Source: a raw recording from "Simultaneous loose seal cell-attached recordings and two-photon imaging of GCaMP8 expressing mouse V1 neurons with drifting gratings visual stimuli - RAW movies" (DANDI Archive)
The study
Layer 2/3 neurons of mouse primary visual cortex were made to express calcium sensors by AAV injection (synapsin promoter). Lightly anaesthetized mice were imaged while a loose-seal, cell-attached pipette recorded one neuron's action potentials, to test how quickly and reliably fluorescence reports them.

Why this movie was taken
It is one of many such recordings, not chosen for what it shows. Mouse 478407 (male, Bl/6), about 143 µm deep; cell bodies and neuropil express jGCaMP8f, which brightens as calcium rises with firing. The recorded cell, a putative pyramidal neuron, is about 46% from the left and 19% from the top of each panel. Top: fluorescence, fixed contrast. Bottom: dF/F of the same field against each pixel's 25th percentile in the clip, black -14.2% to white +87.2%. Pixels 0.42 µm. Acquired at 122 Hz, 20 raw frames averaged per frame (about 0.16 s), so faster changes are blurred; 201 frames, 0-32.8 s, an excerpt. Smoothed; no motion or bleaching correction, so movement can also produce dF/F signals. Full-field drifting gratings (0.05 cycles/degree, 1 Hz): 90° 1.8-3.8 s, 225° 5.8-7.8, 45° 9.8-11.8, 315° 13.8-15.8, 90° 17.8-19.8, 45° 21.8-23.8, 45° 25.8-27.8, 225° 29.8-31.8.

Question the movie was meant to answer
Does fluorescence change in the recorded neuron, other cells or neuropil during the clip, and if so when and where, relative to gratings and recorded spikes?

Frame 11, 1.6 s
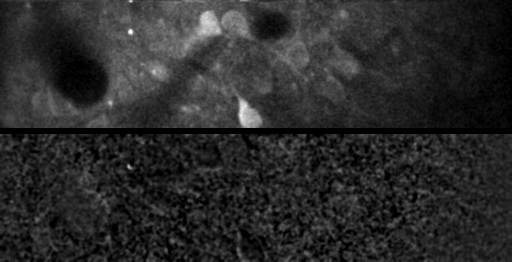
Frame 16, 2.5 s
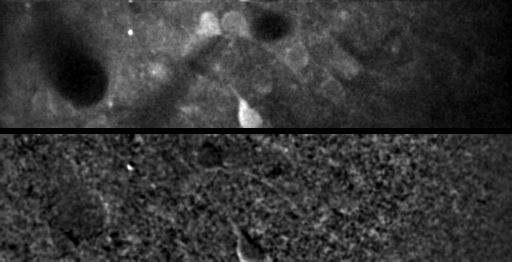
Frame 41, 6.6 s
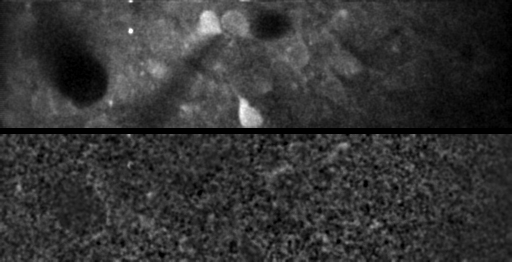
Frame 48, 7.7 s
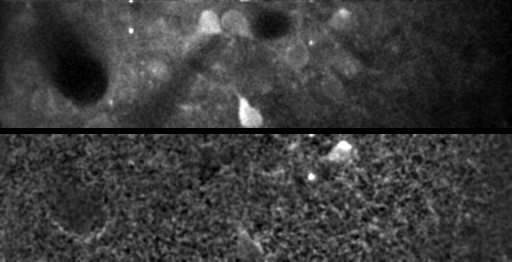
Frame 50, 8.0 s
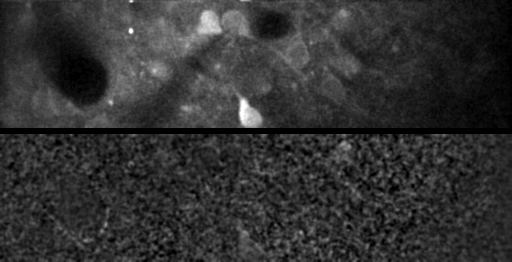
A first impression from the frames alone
Possible local calcium event in the recorded neuron's own dendrite while its soma was silent. The 5.6 s flash was noted as an anonymous neurite. Compared with the dendrite that lights at 12.3 and 28.9 s, it lies on or within about 2 µm of that path and starts parallel to it. The pipette recorded no spikes then, and neither the soma nor the dendritic base brightens. Another soma and the neuropil rise in the same frame. Known biology allows clustered synaptic input to open NMDA receptors or dendritic calcium channels without a somatic spike. If this is the same dendrite, the sensor reports a dendritic event that a spike electrode misses. The identification is inference. A crossing axon, a spine, or a focal shift (the teardrop neuron had paired edges) remain possible.

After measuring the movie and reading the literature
Flash beside dendrite is probably a separate bouton
The brief flash beside the recorded neuron's dendrite while that neuron was silent is real, but it comes from a small spot about 2 µm to the side that flashed three times without the dendrite and did not clearly light in any of the four frames when the dendrite did, so it is probably a bouton on another cell's axon, though it was not traced to one.

Three tests that would settle this could not be run: the 122 Hz order of spot and tail, the electrode trace for small deflections, and tracing the process to its cell. What follows identifies the structure by position and behaviour only.

The first reader saw a neurite flash at 5.6 s close to the recorded neuron's dendrite while the pipette registered no spikes. The flash is real: one spot rises by about 65-70%, over 10 SD, and none of 24 frames with similar displacement shows it. Soma and proximal dendrite stay below 2 SD.

The flash is not centred on the dendrite. In 3 of 3 events the centre lies about 2 µm to its side, where a resting punctum sits that is brighter than the dendrite beside it. The frame 35 tail is fitted better by a straight line leaving the dendrite than by the dendrite itself, and adding the dendrite does not improve the fit. Over the last 4-5 µm the two cannot be separated.

The spot and dendrite brighten at different times. The spot exceeds 4 SD in 3 frames, none with the proximal dendrite above 3 SD. The dendrite and soma light together in 4 frames from two bursts, and the spot exceeds 4 SD in none. Spikes travelling back normally load spines as well as shaft (review), which argues against a spine of this neuron. These are small numbers from one cell.

Several measurements point the other way. Inside the long burst the spot reaches 2.7 and 3.7 SD in frames 177 and 178. The dendrite path next to the spot is at 3.3 SD in frame 35. The tail appears clearly in only 1 of 3 events. A process beyond the spot in frame 100 passed a control-site test but is not favoured by the image fit.

The best account is a bouton on another cell's axon, at about 72%. Flashing puncta are common: 20 sites above 10 SD, with about 0.5 expected within 2.3 µm of this dendrite by chance. In three other movies no unexplained event was found near a recorded dendrite, though little dendrite was visible.

The data treatment matters. A single optical plane projects structures from slightly above and below, so a bouton over or under the dendrite can look adjacent. Averaging 20 frames can merge successive signals in spot and tail. Smoothing widens both. None of these makes a 10 SD spot recur at one place, but they could make separate structures appear joined. The excerpt is 33 s, so event counts are low.

Nearest opened paper: PMC6664352. Bouton transients are known; only this example is left as new. The source paper does not report it in the passages read.

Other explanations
(1) Spine of the recorded neuron driven by synaptic input, about 12%. For: 2 µm is a plausible spine distance; tail merges with the dendrite; spot rises to 3.7 SD in frame 178 during a burst. Against: back-propagating spikes normally load spine and shaft (review), yet 0 of 4 dendrite-lit frames light the spot; it is brighter at rest than the shaft.
(2) Dendrite or spine of another neuron, about 9%. Not excluded; the bead-like shape favours a bouton only by resemblance.
(3) Local calcium event in the recorded dendrite's shaft, the first reader's reading, about 4%. For: 5.5 SD at one on-axis place, 3.3 SD along the adjacent path, 2.0 SD for the fitted segment. Against: the peak is 2 µm off axis, a dendrite segment does not improve the fit, and the spot repeats without the dendrite.
(4) Movement, focus change or noise, about 3%. Against: above 10 SD twice at one place, and matched-displacement frames show nothing. Axial movement was not measurable.

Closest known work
PMC6664352 (opened, passages) is nearest: a review. Same: boutons brighten with their own axon's spikes; back-propagating spikes load spine and shaft; synaptic input gives local spine signals. Differs: general, with its own bouton example in frontal cortex using GCaMP6s. Nothing of principle is left as new here; only one more example beside a spike-recorded dendrite.
PMC10060165 (opened, passages): same preparation and sensor; general remarks on fast small-structure transients and neuropil; analyses somata in V1.
PMC5792425 (abstract opening only): axonal boutons and calcium-mediated activity in L2/3 of mouse visual cortex; deprivation study.
PMC6974354 (abstract opening only): soma-dendrite coupling in V1 layer 5; different layer and sensor.

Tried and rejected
The first direction test for a process beyond the spot had controls that included the spot; redone in a check, it passed in frame 100, but the image fit in a check does not favour it, so I no longer rely on it. In frame 1 the tail direction also passed a fixed-direction test (0 of 800) but not the free-direction one (p 0.07). Correlation of the spot with frame shift was moderate (-0.33, 0.41), so matched-displacement frames were used instead. Burst-frame values depend on baseline, so they were repeated with burst frames left out of the baseline. The third burst (4 spikes) lit the soma to 10.3 SD in frame 85 but the proximal dendrite to only 3.1 SD, so it is not counted as a test; the spot was -1.8 SD. Not possible: sub-frame order of spot and tail, subthreshold electrode signals, tracing the axon, axial movement.

